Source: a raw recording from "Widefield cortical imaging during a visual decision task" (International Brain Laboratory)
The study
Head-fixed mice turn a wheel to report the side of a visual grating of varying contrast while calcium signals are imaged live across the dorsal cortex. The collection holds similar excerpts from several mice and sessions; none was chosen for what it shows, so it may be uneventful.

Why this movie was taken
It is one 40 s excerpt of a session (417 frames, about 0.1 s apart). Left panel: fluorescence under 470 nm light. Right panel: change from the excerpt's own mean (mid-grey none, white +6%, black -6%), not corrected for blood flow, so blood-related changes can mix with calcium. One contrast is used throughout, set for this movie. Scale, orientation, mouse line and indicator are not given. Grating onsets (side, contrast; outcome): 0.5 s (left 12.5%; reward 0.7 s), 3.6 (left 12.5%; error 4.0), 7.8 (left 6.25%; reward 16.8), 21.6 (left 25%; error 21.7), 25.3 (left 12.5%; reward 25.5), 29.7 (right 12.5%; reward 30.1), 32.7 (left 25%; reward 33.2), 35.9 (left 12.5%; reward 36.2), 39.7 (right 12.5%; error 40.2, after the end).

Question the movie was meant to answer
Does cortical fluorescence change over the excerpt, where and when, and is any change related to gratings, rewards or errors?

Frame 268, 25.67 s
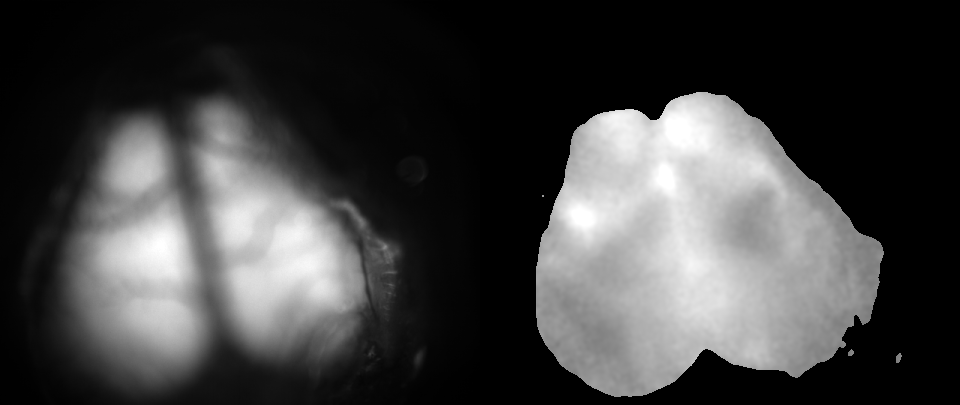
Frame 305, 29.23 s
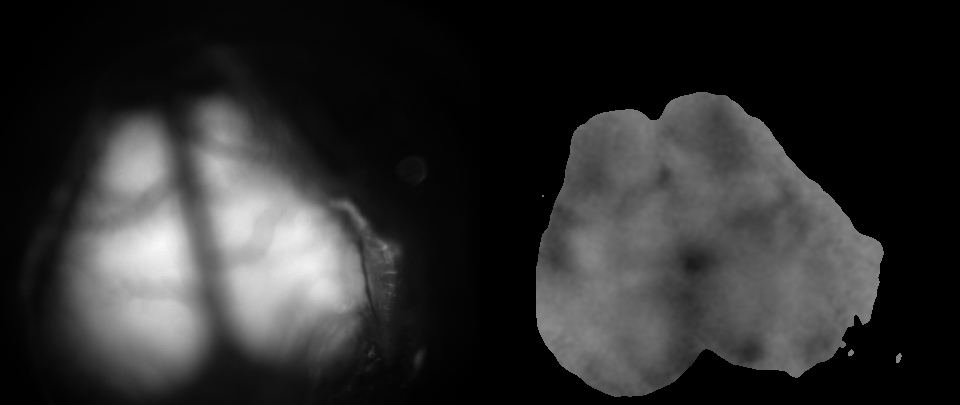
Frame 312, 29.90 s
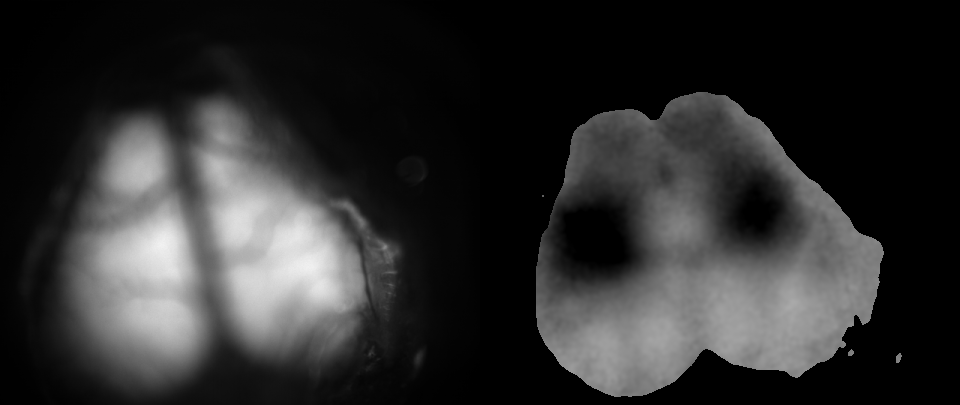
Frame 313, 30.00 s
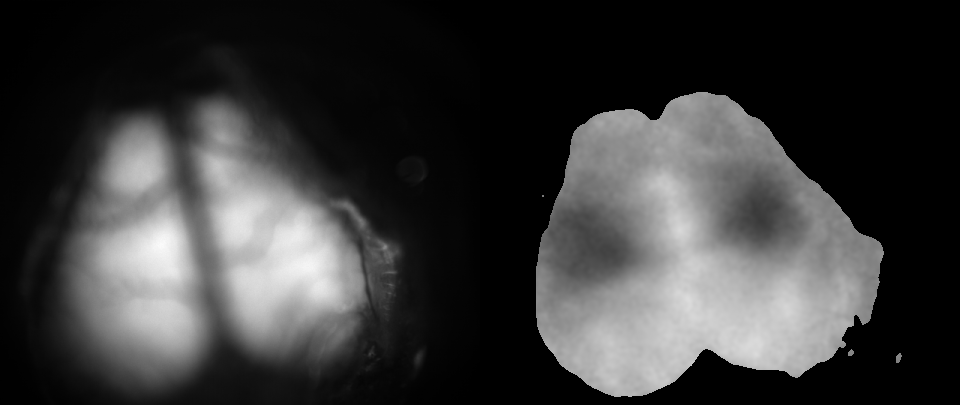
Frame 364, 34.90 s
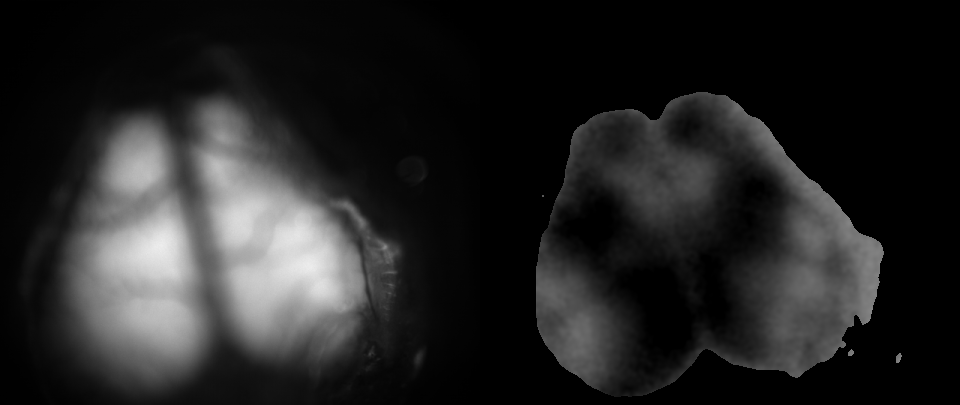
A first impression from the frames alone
Sensorimotor cortex falls silent on both sides within about 0.3 s just before a grating and is released at trial onset. Seen: from near the mean at 29.23 s, two large matching patches fall well below it (about 10% at 29.71 s) and are briefly joined by a bridge across the midline. They shrink by 29.90 s and are only 3 to 4% low at 30.00 s, while posterior and anterior midline cortex stay nearer their means. The fall starts before the 29.7 s grating, and these areas were also low before most other gratings. Established: blood inflow takes about a second, and this task requires a still wheel before each grating. Inference: this is a synchronized pause or shared inhibition of sensorimotor cortex, perhaps active holding still. Its depth, sharp borders and reversal are more than passive rest would readily predict, but a similar collapse near 15.19 s had no grating nearby.

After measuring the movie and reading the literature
Limb cortex dips below rest before a cue
In one trial, fluorescence over what are probably the mouse's limb areas fell on both sides to well below its usual resting level just before a picture appeared and rebounded as the trial began, most likely because movement had stopped, though no movement record was available and the dip below rest could be neural or blood-related.

What could not be tested comes first: no wheel trace, paw video, blood-corrected frames or spikes were available, so the cause of this dip is inferred.

What is seen is solid for one event. Two matching patches, probably limb somatosensory cortex, dim together before the 29.7 s grating. They go from about -1.5% at 29.23 s to -10.3% at 29.71 s, the lowest of the film, and are at -2.9% by 30.00 s; lateral posterior cortex stays near its mean until everything rises. The image is stable to 0.02 px and 9 of 9 ROI placements agree. The values come from unclipped fluorescence, and rest is measured inside the same excerpt, so display scaling and the excerpt mean do not create it.

The first reader's account needs trimming. The descent starts at 28.75 s from +5.8%, the end of a bright epoch. Borders look sharp partly through clipping. The rebound is cortex-wide, and the supposed twin at 15.19 s is ordinary rest. The unusual part is the last step: about 5 points below rest for 0.3-0.4 s.

Patches are low before gratings in 4 of 6 films (5 of 6 relative to posterior cortex; uncorrected), not in FD_36. Deep troughs are mainly seen in mouse FD_28: 7 of 36 troughs there, 5 of those 7 near a grating, against 1 of 35 in three other mice.

The best explanation is the stop itself plus the task rule. IBL mice must keep the wheel still for 400-700 ms before each grating, so a grating always follows a stop, and the trial's lateness suggests movement delayed it. One measurement is against tight timing: image micro-motion ended at 28.46 s, earlier than that rule would require, though it does not measure the wheel.

An active hush is not shown. Troughs near gratings are not deeper overall (p about 0.25); matched for fall size the difference is borderline (p=0.06) and fades with a stricter cut (0.23). Later gratings follow shallower troughs, and a fall as fast but shallower at 22.98 s has no grating ahead for over two seconds. A blood contribution is possible: in one film of six depth carries into the next peak significantly. But the step is fast, leaves no vessel imprint, and in FD_28 depth does not track earlier activity.

The nearest known result is PMC8186564: motor cortex activity falls before a stimulus as trained mice move less. What remains new is a brief trough below rest in probable limb cortex, mainly in one mouse. Aligning 405 nm-corrected data to wheel stops inside and outside the pre-grating period would decide it.

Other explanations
(a) Active holding-still inhibition specific to the pre-grating period: about 15-20%. For: 5 of 7 deep FD_28 troughs sit near gratings; among troughs after a fall of 8% or more, 5 of 10 near gratings are deep against 2 of 12 away (rank test on depth p=0.06; with falls of 10% or more p=0.23). Against: all minima, near versus away, do not differ (FD_28 -5.9 v -5.5, p=0.26; others -4.8 v -4.4, p=0.25); later-than-minimum gratings follow shallower troughs (rho +0.34, p=0.01, all mice); 22.98 s falls as fast with no grating for over 2 s. Decisive test (wheel stops inside and outside the pre-grating period) cannot be run here.
(b) Blood alone: about 10%. Calcium-independent changes comparable to sensor signals are documented (PMC12119086), but a 6% step in 0.3 s with 7-8% rebound in two to three frames is fast.
(c) Motion, lamp or projection/averaging artefact: <5%. The 40 s excerpt could not produce the dip, but it makes rare events hard to count.
(d) Grating-driven suppression: <5%. The fall starts about 0.9 s before the grating.
(e) Chance extreme of ongoing bilateral fluctuation: about 10%; 7 deep troughs in one mouse are few.

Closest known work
Nearest: PMC8186564 (Orsolic 2021, passages read). Trained mice had to withhold licking and running to start the stimulus; widefield activity in MOp and MOs decreased before stimulus onset together with reduced overt movement, then rose in anticipation. Same: task-enforced stillness with a drop before the stimulus. Left as new: a brief trough below rest in probable limb somatosensory patches on single trials, ending with trial onset.
PMC8285666 (Esmaeili 2021, passages read): transient suppression of orofacial sensorimotor cortex in imaging and spikes that helps withhold licking; differs in body part and in being evoked by a whisker cue.
PMC8324299 (Zatka-Haas 2021, passages read): wheel task with 0.3-0.7 s enforced stillness; movement signals widespread, strongest in MOp/SSp. Fits the post-onset rise; no pre-stimulus dip in the passages read.
PMC7758730 (Jacobs 2020, passages read): quiescent-period analysis, blood-corrected; slightly lower baseline fluorescence before Choice trials, low-frequency changes largest in somatomotor cortex.
PMC9671502 (Mitelut 2022, passages read): stereotyped motor and limb cortex signals seconds before self-initiated pulls, with reduced body movement beforehand.
PMC12119086 (passages read): GFP controls show calcium-independent changes comparable to sensor signals.

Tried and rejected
Motion, saturation, repeated frames: rejected as causes. ROI placement: 9 of 9 give the same minimum. Longer excess wait gives a deeper trough: rejected, opposite sign. All minima near gratings deeper than others: not significant. Matched for preceding fall size: p=0.06 at 8%, p=0.23 at 10%, other mice p=0.35 and 0.32. Depth against activity 1-3 s earlier: none in FD_28, rho -0.46 (p=0.003) in other mice. Depth against fall size: rho -0.50 FD_28, -0.59 others, but fall size contains depth, so this is partly built in. Vessel imprint in the fall map: none. Micro-motion as a stop marker: ends 28.46 s, earlier than expected, weak in other FD_28 movies (r 0.14, 0.26). 15.19 s as a twin: rejected. ROIs were placed from variance maps, not an atlas. Ten searches found no report of this exact event.

